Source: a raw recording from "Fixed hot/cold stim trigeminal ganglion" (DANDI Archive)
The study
Larval zebrafish are imaged while flowing water is warmed and cooled in a fixed sequence, to ask how neurons of the trigeminal ganglion (head somatosensory neurons) and lateral hypothalamus respond.

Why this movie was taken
It is one of several planes (index 3) from fish 49, 5 days old, nac -/-; Elavl3-H2B:GCaMP6s, each with its own run; nobody chose it for its content. Nuclear GCaMP6s brightens as calcium rises. The file name says 'vglut', possibly an undocumented second label. Single panel aimed at the trigeminal ganglion; neighbouring brain and ganglia may appear, and nothing is labelled. 0.434 µm pixels, field about 167 µm; 0-1073 s, 198 frames, 5.4 s averaged per frame, so brief events are blurred. Fixed contrast, light smoothing, no motion or bleaching correction; sideways or depth shifts can mimic activity. Approximate water temperature: 25 °C at 0 s; 19 at 78 s; 25 at 106 s; 31 at 162-176 s; 29 at 195 s; 34 at 228 s; 32 at 254-319 s; 19 falling to 18 at 412-498 s; 25-26 at 543-628 s; 32 at 662-731 s; 26 at 807 s; 24 at 869 s; 18-19 at 922-971 s; 29 at 1008-1025 s; 26 at 1052 s; 32 at 1073 s.

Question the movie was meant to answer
Does nuclear calcium signal in this plane change with water temperature, and if so in which cells and when?

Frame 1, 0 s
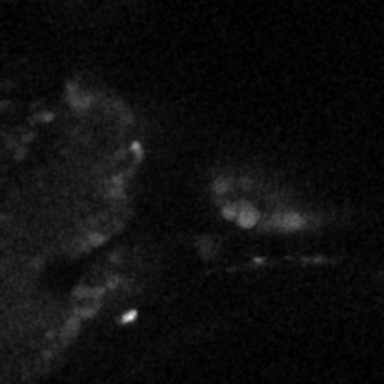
This plane probably holds two linked parts of the temperature-sensing pathway: the edge of the brain, and beside it a small cluster of neurons in the position expected of the trigeminal ganglion. Trigeminal neurons send one branch into the skin of the head and another into the hindbrain. In other work on larval zebrafish, some of them respond to warming or cooling, partly through TRP channels in their endings, and pass this on to brain circuits that guide swimming. When such a neuron fires, calcium enters the cell and spreads into the nucleus, where histone-bound GCaMP6s brightens, lagging and outlasting the spikes. The warming and cooling sequence will test which cells do this, and whether they follow absolute temperature or its change.

At 25 °C, before any step, two large, rounded nuclei, the bigger about 10 µm across, stand out in the cluster, with fainter neighbours; brain nuclei are dimmer and crowded along its margin. One frame cannot separate resting calcium from sensor level or focal depth, so no cell can yet be called active. The brightest body, isolated outside the brain, and the thin strand below the cluster fit poorly with round neuronal nuclei; they may be autofluorescent or pigment cells, or the second label.

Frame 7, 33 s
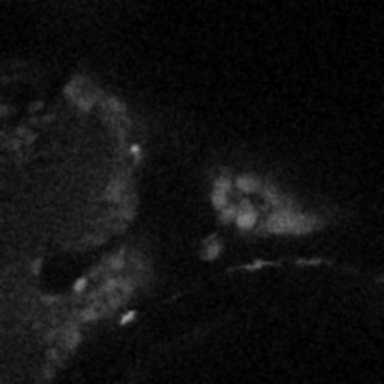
The trigeminal cluster shows no convincing response yet; most of this change probably comes from the tissue moving in depth. Within about 11 s, more nuclei appear in the ganglion, forming a ring around a darker centre that may hold nucleus-free cytoplasm or axons. Over the same seconds the brain lobe beside it fills in, the thin strand sharpens and the isolated bright body fades. Such different structures changing together fits a new optical section better than shared firing, and the picture then nearly settles. The two nuclei that stood out at 0 s therefore owed some of their prominence to focal depth.

One brain cell is the exception. Its nucleus, bordering the dark, nucleus-poor pocket, brightens abruptly between 27 and 33 s while its neighbours stay steady. That looks like calcium entering during a burst of spikes within the last few seconds. Whether early cooling drove it or it fired spontaneously is unknown; a slow decay would support a calcium event, and recurrence at later coolings a thermal one.

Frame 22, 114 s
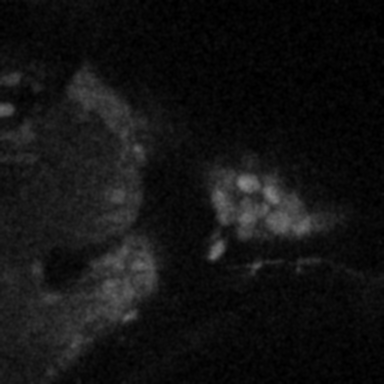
The cooling step draws no clear calcium response from the trigeminal neurons in this plane, but one brain neuron may answer it. As the water falls to about 19 °C, the ring of nuclei stays recognisable and its largest nucleus roughly steady, while a few neighbours dim slightly. The cell just outside the ganglion fades over the same period as the compact body at the brain edge brightens, so slow depth drift probably contributes.

A small nucleus at the far end of the brain lobe brightens from 38 s, about doubles by 44-54 s as the water passes 23-22 °C, and is back to background by 71 s. The nuclei around it stay steady, so this is more likely calcium from firing than focus. It ends while the water is still cooling, which would suit a cell that reports the start of cooling and then adapts; recurrence at later coolings would separate that from chance. The nucleus beside the dark pocket, by contrast, is back to background by 44 s and does not flare near the coldest point, so its event was probably spontaneous.

Between 98 and 114 s, as the water returns to about 25 °C, new nuclei fill the ganglion's dark centre, the brain lobe broadens, the outlying cell changes shape and the compact body fades. This is mainly a new tissue section, perhaps after a body movement or thermal shift. Some newly bright ganglion nuclei may also carry raised calcium; they need following through the warming.

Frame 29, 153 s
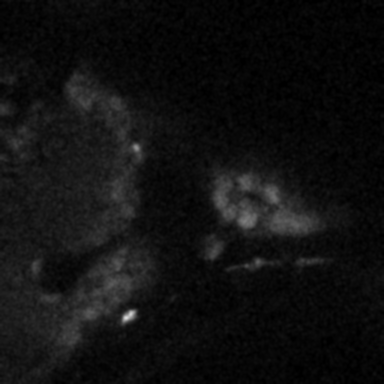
Most trigeminal neurons show no calcium response as warming begins, but one at the ring's upper corner, on the side away from the brain, may be starting to respond. From 114 to 131 s, with the water still near 25 °C, the ganglion nuclei hold steady. By 142 s, and further to 153 s (about 28 °C), the ganglion's centre darkens and the ring re-forms, the outlying cell fades and rounds, and the brain lobe thins. Thermal movement of the tissue or a small body movement could cause this.

The upper ring nucleus, newly bright at 114 s, dims back to the level it had in the ring section before the cold step, so its earlier brightness was focus. The corner nucleus does not: by 153 s it is about one and a half times as bright as in that earlier, similar section. Calcium entering as the head skin warms would explain this, although the difference is still small. The ring's lower nucleus also looks brighter again, but only as bright as this section made it before.

The compact body beside the brain flares, but it also brightened near 19 °C, so depth explains it better than temperature. Its small, two-lobed shape hints at a non-neuronal cell outside the brain.

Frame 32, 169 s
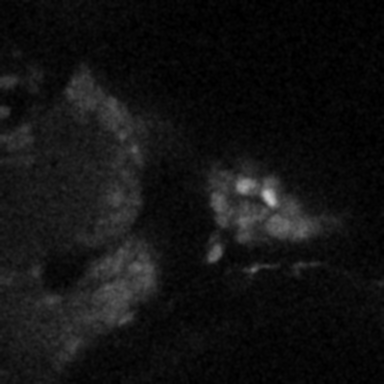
One trigeminal neuron now responds convincingly to warming, and a second may be joining it. The nucleus at the ring's upper corner reaches about twice its earlier level in this section by 158 s, near 30 °C, before the section has changed much; by 163-169 s it is the brightest in the ganglion. Calcium entry during firing explains this better than focus, probably driven by heat-gated channels in the skin endings. In other work on larval zebrafish, trigeminal nociceptors respond to noxious heat, Trpv1 is a heat receptor, and 31.5 °C is already mildly aversive (PMC12633415).

The tissue moves in depth over the same seconds: the compact body fades, the brain lobe broadens and the ring's centre fills, much as at 114-131 s. The neighbouring upper nucleus brightens with that move, but at 169 s it is only about a fifth brighter than it was in the same section at 25 °C, so most of its rise is focus and a calcium response is only beginning to show. Most other ganglion nuclei match their 25 °C brightness, so the response is selective.

A fall as the water cools toward 29 °C and a return near 34 °C would support warm sensing.

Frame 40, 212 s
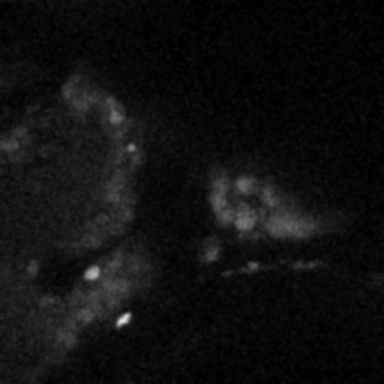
The upper trigeminal neuron now gives a clear, late warm response, and both warm-candidate cells then return to baseline. The upper nucleus keeps brightening after the water levels near 31 °C and peaks at about 180 s, roughly 1.7 times its brightness in the same section at 25 °C. The corner nucleus, which led, is already declining by then. The upper cell probably fires later or more gradually, with the nuclear sensor adding lag.

Both fall as the water cools to 29 °C. From 196 to 207 s the section also changes: the ring's dark centre reopens, the brain lobe thins and the compact body flares. Even so, both are still well above their cool level for that section at 201 s. By 212 s both have reached it, although the water has climbed back to nearly 33 °C. Their calcium therefore does not simply follow absolute temperature; adaptation or a delay before the next response could explain this.

Brain neurons now begin to respond. Two neighbouring nuclei in the brain's rim, on the far side from the lobe, brighten between about 196 and 212 s without any such brightening in matching cool sections. Separately, a nucleus bordering the dark pocket rises at 207 s and flares at 212 s. It lies about 9 µm from the cell that flared at 33 s, so this is a different neuron, probably in a brief spontaneous or movement-related burst.

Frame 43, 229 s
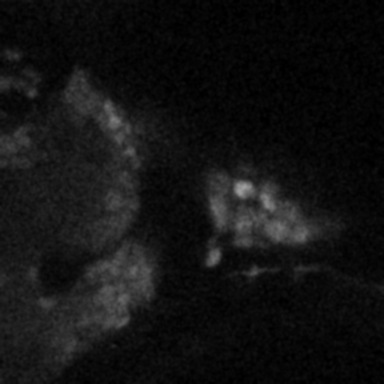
Brain-rim neurons respond first to the climb to 34 °C; the upper trigeminal neuron follows only at the end. One of the two rim nuclei that began to brighten before 212 s reaches about three times its level in matching cool sections by 218 s and stays there to 229 s, and its neighbour remains raised. A nucleus deep in the brain flares once at 218 s. Sustained firing in warm-driven circuits could load the rim nuclei with calcium this way.

The two warm-candidate trigeminal nuclei also brighten from 212 s, but the section is shifting as it did near the first peak: the compact body fades out, the brain lobe broadens, the ring's centre fills and its lower nucleus dims. Up to 223 s both are only about as bright as in the same section at 25 °C, so this early rise is focus. By 229 s the upper nucleus is about a quarter brighter than that baseline, a probable second calcium response lagging the temperature. Its corner neighbour is still at baseline, despite having responded first and strongly near 31 °C, so it may have adapted.

The brain nucleus beside the dark pocket falls by more than half by 218 s and is near background by 229 s, a brief calcium event that ended while the water was still warming.

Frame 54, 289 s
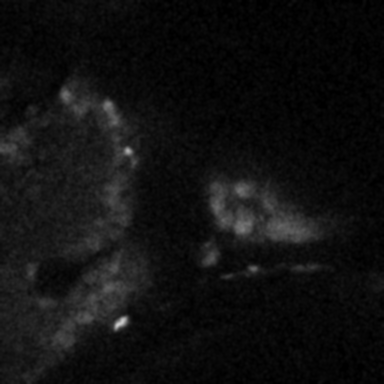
The upper trigeminal neuron repeats its warm response and then adapts while the water stays warm. Its nucleus keeps brightening to a peak at about 245 s, twice its brightness in the same section at 25 °C, some 15 s after the 34 °C peak. Calcium probably built up during firing, with the nuclear sensor lagging. The corner neuron reaches only about 1.3 times its matched level, far less than near 31 °C.

Both dim sharply between 251 and 261 s, when the section also shifts: the compact body flares, the brain lobe fades and the ring's lower nucleus brightens. Focus takes part of the signal, but the upper nucleus is still about 1.4 times its cool level for the new section at 261 s. That excess is nearly gone by 277-289 s at a steady 32 °C, so its calcium falls under held warmth. Firing mainly on the way up to the peak, or above about 32 °C, would fit.

The brain-rim nuclei behave differently. Two of them stay about twice as bright as in matching cool sections from 229 to 289 s, and a third at the rim's tip slowly emerges, though that one also varies with focus. Downstream neurons may hold a sustained warm signal while the trigeminal input seen here adapts.

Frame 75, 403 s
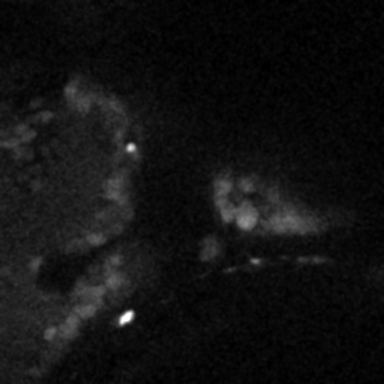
Cooling from about 32 °C switches brain neurons in opposite directions, while the trigeminal neurons show no separable change. The two brain-rim nuclei stay bright until about 327 s and then fade as the water leaves 31 °C; both have fallen most of the way to background by 349-359 s, near 28-27 °C. They behave like warm-driven cells that follow the level of warmth. A nucleus deep in the brain also flares at 294-299 s, still at 32 °C.

The nucleus at the lobe's far end, quiet through the warm period, brightens abruptly between 365 and 370 s at about 26 °C, peaks near 376 s at roughly five times its background, and decays through 403 s while cooling continues. Its neighbours stay steady, so this is a calcium event. It is probably the cell that brightened during the first cooling, which favours firing driven by the fall in temperature, followed by adaptation.

In the ganglion, the upper neuron had already returned to its cool level before 327 s, so its further dimming is mainly focus. The ring's lower nucleus becomes the brightest, but it reaches that level while the water is still near 25 °C and gains almost nothing by 19 °C. It also looks larger and rounder, as if cut nearer its middle, while the compact body brightens, the outlying cell softens and the tissue shifts sideways by 2-3 µm. Movement of the section explains it better than cold-driven firing.

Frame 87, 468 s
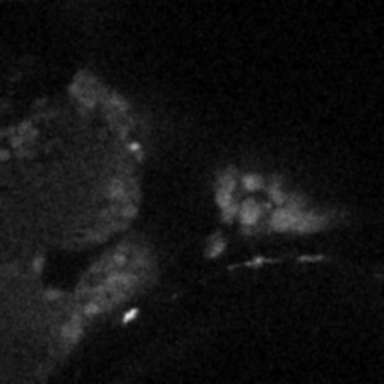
Held cold drives no sustained calcium signal in any neuron that stands out here. The far-end brain nucleus that flared during cooling goes on decaying and is near background by about 425 s, although the water stays at 18-19 °C; it therefore reports the cooling rather than the cold itself.

The lower trigeminal nucleus stays bright through about 440 s, then dims gradually. Its outline also changes, narrowing and dividing into an upper and a lower part, as if the section were leaving one nucleus and entering another. Cold-driven firing is not needed to explain it.

The upper, warm-candidate nucleus reappears from 447 s and is clear by 458-468 s, in water far too cold for heat drive. This shows how bright the cell looks at rest when it returns to focus. It does not weaken the warm responses near 31 and 34 °C, which stood well above resting brightness in matching sections.

The tissue is sliding slowly back in depth: the compact body dims, the outlying cell sharpens and the brain lobe broadens. Because temperature barely changes, this drift may be delayed mechanical relaxation.

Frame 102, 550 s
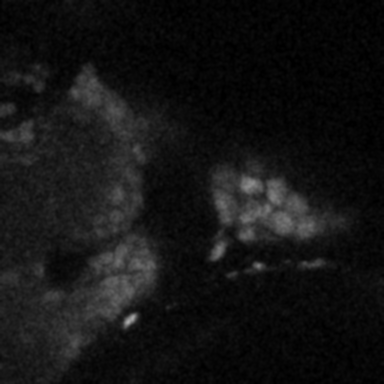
The trigeminal neurons show no separable cold response through the end of the cold hold and no calcium response to rewarming; the large change is the tissue moving in depth. Near 18 °C, from 468 to 496 s, the ganglion changes little. As the water rises toward 25-26 °C, its lower nucleus fades into smaller profiles, most clearly from 534 to 550 s, while new nuclei fill the ring's centre. The compact body dims, the brain lobe broadens and shows a cleft, and a bright speck at the brain edge is lost. The 98-114 s rewarming brought a similar change, so rewarming from cold probably moves the section mechanically.

The upper warm-candidate nucleus brightens and its corner neighbour becomes distinct by 550 s, but both are then almost exactly as bright as at 114-131 s, in a similar section at the same temperature. That is their resting brightness in good focus. A fast 7 °C rise that ends near 25 °C therefore does not visibly activate them, which argues against a response to warming at any temperature and favours a threshold above 25 °C.

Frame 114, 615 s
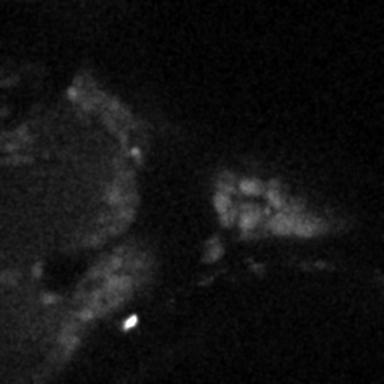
The trigeminal neurons show no distinct calcium response while the water holds near 25-26 °C; the tissue is drifting slowly back in depth. Over about a minute, the ring's dark centre partly reopens, the outlying cell fades and rounds, the thin strand breaks up, the brain lobe dims and the compact body brightens steadily. Coordinated, gradual change across such different structures suggests mechanical relaxation after rewarming, so movement need not keep step with water temperature.

The upper warm-candidate nucleus stays distinct but dims modestly, and its corner neighbour loses more of its prominence. Calcium could be falling because warming has stopped, as expected if these cells sense temperature change, but the shared drift gives an equally good explanation.

Two small brain nuclei beside the dark pocket stand out gradually, mainly from about 583 s. Unlike the abrupt flares at 33 and 212 s, this slow emergence alongside the returning speck at the brain edge looks like refocusing, not a burst of firing.

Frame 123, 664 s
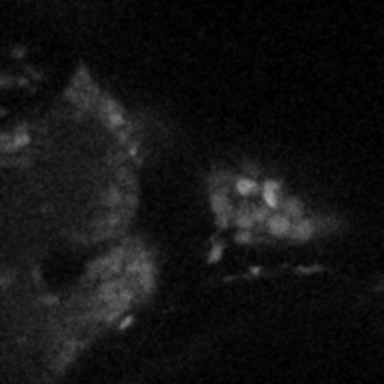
The corner trigeminal neuron responds again as the water nears 32 °C; its upper neighbour responds weakly at most. Through 643 s the tissue drifts on: the compact body and outlying cell dim, the thin strand lengthens, and both candidates stay modest. Between 648 and 654 s the section then jumps back toward the filled one, and it goes on moving to 664 s, with the ring's centre filling and the brain lobe broadening. By 654 s the upper nucleus is brighter than at 615 s, but the section has already moved past its 615 s position. It is no brighter than at about 590 s, in 25 °C water, so focus explains most of that rise.

The corner nucleus exceeds focus: at 659 s, near 31.5 °C, it is about one and a half times its brightness in matching cool sections, and it is the ganglion's brightest at 664 s. Calcium entry during firing, probably driven by warmed skin endings, fits. The upper nucleus reaches only about a quarter above its matched level at 659 s, far less than near 34 °C.

The brain-rim nuclei also return: one is still at background at 643 s and more than doubles by 664 s, its third rise above about 30 °C. Nuclei deep in the brain flare at 659 s.

The compact body dims on both sides of its best focus, so its brightness alone, which I used earlier, does not give depth. The coming hold near 32 °C will test adaptation.

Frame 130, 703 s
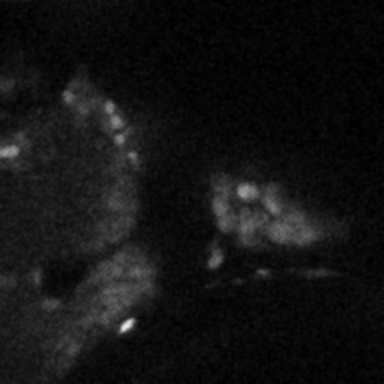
Brain neurons hold their warm signal through the 32 °C hold, while the corner trigeminal neuron adapts. Along the brain's rim, a row of three nuclei brightens progressively to two or more times its level in matching cool sections by 697-703 s, and a nucleus deep in the brain, on the side away from the ganglion, rises several-fold. Focus cannot explain this, because none of these cells looks so bright in any cool section. Sustained firing in circuits downstream of the skin endings is likely, though direct warming of brain tissue could also drive it.

The tissue first moves further in depth, hiding the compact body from 670 to 686 s, then returns. By 692 s the compact body, broad brain lobe and strand look much as they did at 664 s, yet the corner nucleus is dimmer and back at its resting level for this section, while the upper one is little changed. Firing in the corner neuron has probably adapted, with calcium clearing from its nucleus. The upper nucleus stays only slightly above its cool level, so it gives at most a weak sustained response.

The corner cell's further dimming by 697-703 s is less informative, because the section moves on: the compact body flares, the strand breaks up and the ring's centre darkens.

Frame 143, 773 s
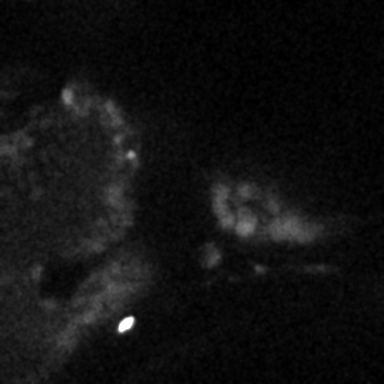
The brain's warm-driven neurons stay active to the end of the 32 °C hold and switch off as cooling begins. The nucleus deep in the brain keeps rising in bursts to a peak near 735-741 s, then collapses by 752 s after barely 1 °C of cooling. The rim nuclei stay bright through about 746-752 s and are fading by 773 s, as the water falls to about 29 °C. Because these cells rise and fall with warmth in more than one cycle, they probably carry a sustained warm signal.

The upper trigeminal nucleus loses brightness by 714 s with the water still at 32 °C, but it is then simply at its resting level for the new section, and its later fading also follows focus. The lower nucleus becomes the ganglion's brightest while the brain lobe dims, much like the cooling after 327 s, so tissue movement again explains it.

One nucleus in the brain lobe, near the cleft, flares at 763 s, is nearly back to background at 768 s and has gone by 773 s, while its surroundings barely change. The flares at 33 and 212 s faded over the same two frames, so a brief burst of firing is the likeliest cause. It lies about 10 µm from the 212 s cell, making it a third neuron.

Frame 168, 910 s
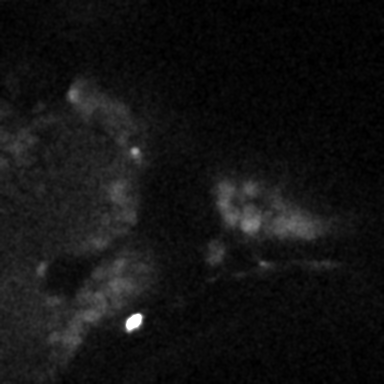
A brain neuron at the lobe's far end fires with each phase of cooling, while the trigeminal neurons show no distinct cold response. Its nucleus brightens from 795 s, at about 27 °C, peaks near 812 s and decays to background by about 844 s, once the fall has almost stopped near 25 °C. When faster cooling resumes after 869 s it brightens again within seconds, stays raised to about 888 s and fades by 910 s although the water is still cooling. It is probably the cell that responded at 44-54 and 370-376 s. Surrounding nuclei and the section are similar when it is bright and dim, so this looks like a transient response to falling temperature rather than passage through focus.

The ganglion's lower nucleus stays brightest throughout, at 25 °C as much as at 20 °C, and does not step up during the faster cooling. Focus explains its prominence better than cold-driven firing.

The upper warm-candidate nucleus is faint through 817 s, then becomes modestly clearer by 866-888 s despite the colder water. The outlying cell softens and re-forms, the brain lobe narrows then broadens, and the strand lengthens over the same period, so slow depth drift probably explains this too. The tissue also creeps sideways by about 2-4 µm.

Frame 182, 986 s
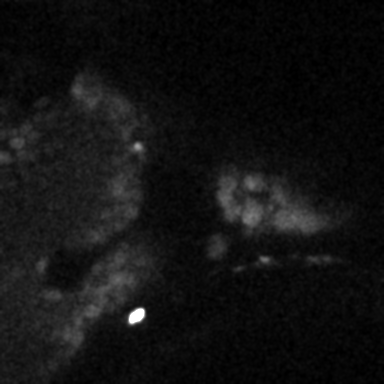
The trigeminal neurons repeat the pattern of the first cold hold, again without a separable cold response. At 18-19 °C the ganglion's lower nucleus stays brightest through 937 s, then dims gradually and divides into a paler upper and a brighter lower part. The upper warm-candidate nucleus meanwhile grows clearer from about 948 s and is distinct by 975-986 s. This exchange between the same two nuclei occurred late in the first cold hold too, and slow mechanical settling of cooled tissue through the focal plane could explain both. The ganglion and brain have also moved together by about 3 µm, mostly by 937 s.

The brain nucleus at the lobe's far end, which fired as cooling resumed, falls to background by about 920 s and stays there through the cold hold. As in the first hold, it signals the fall in temperature and not the cold that follows. A few nuclei deeper in the brain brighten gradually, through refocusing or weak activity.

By 986 s rewarming has begun, without a clear step in either warm candidate. The upper one is visible in the cold, giving a useful baseline for the coming rise to 29 °C.

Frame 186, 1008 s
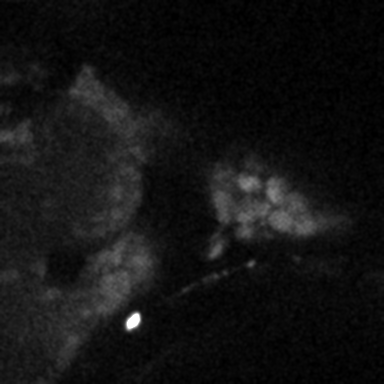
The rewarming from about 19 to 29 °C moves the tissue but draws no clear calcium response from the two warm-candidate trigeminal neurons. The upper nucleus is little changed at 991 s, then brighter at 997 and 1002 s before levelling off; its corner neighbour emerges slightly later and is about as bright by 1008 s. By then both are close to the brightness they had at 25 °C in similar filled sections, so good focus explains the rise. A 10 °C rise in about 30 s is therefore not enough by itself, which again favours a threshold near 30 °C over a response to the rate of warming.

Over the same seconds the ganglion's lower nucleus breaks into smaller profiles, the ring's centre fills, the outlying cell elongates, the brain lobe broadens and the bright brain-edge speck disappears. This repeats the earlier rewarmings from cold, supporting thermal movement of the tissue. The ragged strand below the ganglion fades by 1002 s and a beaded one at a different angle appears by 1008 s, probably a separate fibre entering focus rather than one strand moving. The hold near 29 °C may help separate calcium from focus.

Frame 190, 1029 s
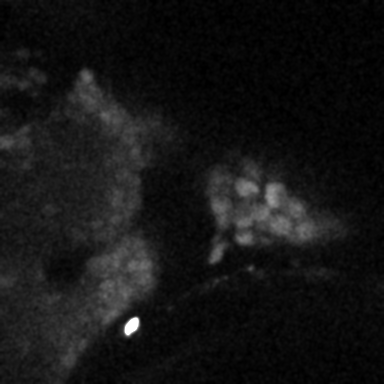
The corner trigeminal neuron brightens modestly through the hold near 29 °C, while the upper one stays at its resting level. From 1008 to 1029 s the corner nucleus rises by about a fifth, to some 1.3 times its brightness in the closest 25 °C sections; the upper nucleus is nearly level and no brighter than there. Weak firing from warmed skin endings could raise the corner cell alone, as it did most clearly on the first warming. But this section lies slightly beyond any seen at 25 °C, with other nuclei also at their sharpest, so better focus could account for it.

The brain-rim nuclei are at most slightly raised, which fits cells that need warmer water.

The tissue is still moving in depth. By 1013 s the beaded fibre fades; the compact body enlarges gradually and small nuclei along the ganglion's lower edge become distinct. The fibre partly reappears by 1029 s, supporting passage through focus. Cooling toward 26 °C has only just begun, so no test of a fall is available yet.

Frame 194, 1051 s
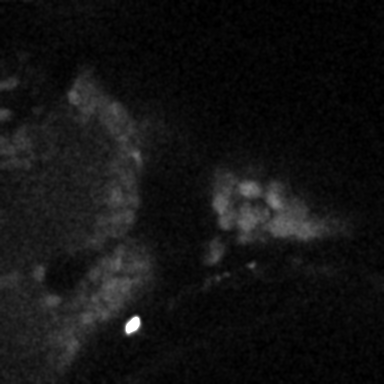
The corner warm-candidate neuron loses signal late in the cooling toward 26 °C, while its upper neighbour dims only slightly, but the tissue changes depth at the same time. Both nuclei first brighten a little to 1040 s, with the water already down to about 27 °C. Rising while the water cools is hard to credit to heat drive and suggests focus, or slow sensor accumulation in the corner cell. The corner one then drops by 1046 s and again by 1051 s.

Over the same last two frames the ganglion's small lower nuclei merge, its dark centre reopens, the outlying cell fades and rounds, and the speck at the brain edge sharpens, one of the largest changes of section in the recording. By 1051 s both nuclei are close to their 25 °C brightness for this section, so defocus accounts for much of the loss, and any calcium signal has largely ended.

Two small brain nuclei beside the dark pocket emerge together by 1046 s, as a similar pair did before 615 s in 25-26 °C water. Their return with this section supports refocusing over firing. The far-end brain nucleus, which fired during earlier coolings, stays quiet in this short one, which stops at about 26 °C.

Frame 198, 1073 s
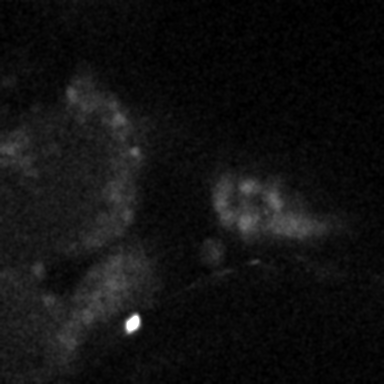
A brain-rim neuron responds to the last warming, while the two trigeminal warm candidates give no convincing response before the recording ends. The rim nucleus that was raised in each earlier warm period is at background at 1062 s and doubles by 1073 s as the water reaches about 32 °C, well above its level in matching cool sections.

The upper trigeminal nucleus dims by 1057 s and further by 1062 s, then recovers little; its corner neighbour becomes modestly clearer by 1068-1073 s. Their earlier calcium responses peaked some seconds after the water reached its maximum, so the recording may stop too soon. Focus also limits the test: the compact body dims to 1062 s and brightens again, the brain lobe narrows and then broadens, and the fibre sharpens and fades. The outlying cell ends rounder and fainter than at 1051 s, so the section has not fully returned.

Across the run, the best support for warm-driven calcium in trigeminal neurons is the comparison of filled sections: near 31 °C both cells, and near 34 °C mainly the upper one, rose far above their brightness at 114-131 s in 25 °C water, while other ganglion nuclei did not. No cold-driven trigeminal response could be separated from movement.

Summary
Trigeminal neurons carry temperature signals from the skin of the head into the hindbrain. In other work on larval zebrafish, trigeminal nociceptors respond to noxious heat, with Trpv1 among the receptors, and 31.5 °C is mildly aversive (PMC12633415). Firing lets calcium into the nucleus, where H2B:GCaMP6s brightens. In the probable trigeminal ganglion here, two neighbouring neurons responded to warmth. The corner cell led near 30-31 °C (158-169 s), reaching about twice its brightness in matching cool sections, and responded again at 659 s. The upper cell peaked later, at about 180 s (1.7 times) and 245 s (twice), then fell to rest within about 40 s although the water stayed at 32 °C.

Brain neurons showed longer warm signals. Nuclei along the brain's rim stayed bright from about 212 to 330 s and from 660 to 760 s, and one rose again at 1073 s. A nucleus deep in the brain burst repeatedly near 32-34 °C. A neuron at the far end of the brain lobe fired transiently during cooling. Three different brain nuclei flared briefly at 33, 212 and 763 s.

The tissue repeatedly moved in depth, most strongly when cold water was rewarmed: the ring of nuclei at 212 s becomes a filled ganglion at 550 s, then a ring again by 910 and 1073 s. Many apparent changes are therefore new cells entering focus.

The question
Yes, in a few cells. Comparing frames with matching sections, most ganglion nuclei are equally bright in warm and cool water, but the upper and corner trigeminal neurons are not. The clearest test uses the filled section: at 114-131 s and 550-590 s, near 25 °C, both have the same resting brightness, which they greatly exceed near 31 °C and, for the upper cell, 34 °C. Their prominence near 25 °C and their return in the cold are resting brightness in good focus. Fast rewarming to 25 °C did not activate them, and rewarming to 29 °C gave at most a weak rise in the corner cell, so they probably need about 30 °C. They do not simply follow absolute temperature: both were at rest at 212 s in nearly 33 °C water, responses weakened with repetition, and the last warming ended without a clear one. Brain-rim nuclei follow held warmth more faithfully, above about 30 °C. The lower trigeminal nucleus was as bright at 25 °C as at 19 °C, so no cold-driven trigeminal response was found. The far-end brain neuron was active in four cooling phases, at 44-54, 370-376, 795-817 and 871-888 s, and quiet in held cold.

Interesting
1. The far-end brain neuron brightened during falling temperature and faded before or soon after the water became cold. It may report cooling rather than cold. I am fairly confident of calcium events, less that all four are one cell or truly temperature-locked; it stayed quiet in the short cooling from 29 to 26 °C. Repeated cooling ramps of different rates with depth-tracked imaging would test this.

2. The corner neuron responded first and adapted quickly; the upper one responded later and most strongly near 34 °C. Both adapted, while brain-rim neurons stayed active. The brain may turn transient skin input into a sustained warm signal, or receive it from other trigeminal cells or from its own warming. Confidence in the different time courses is moderate, in the cause low. Long warm holds with volumetric imaging, then staining for Trpv1, would test it.

3. The brain nuclei that flared at 33, 212 and 763 s lie about 9-10 µm apart and each faded within about two frames, at three different temperatures. Spontaneous or movement-related bursts are likely. Imaging with tail recording at constant temperature would test this.

4. The compact body outside the brain became nearly twice as bright after about 780 s as it had been earlier in similar sections, so focus alone may not explain it. It may be a pigment, immune or second-label cell. Confidence in its identity is low. Spectral imaging, label-free siblings and depth stacks would help.

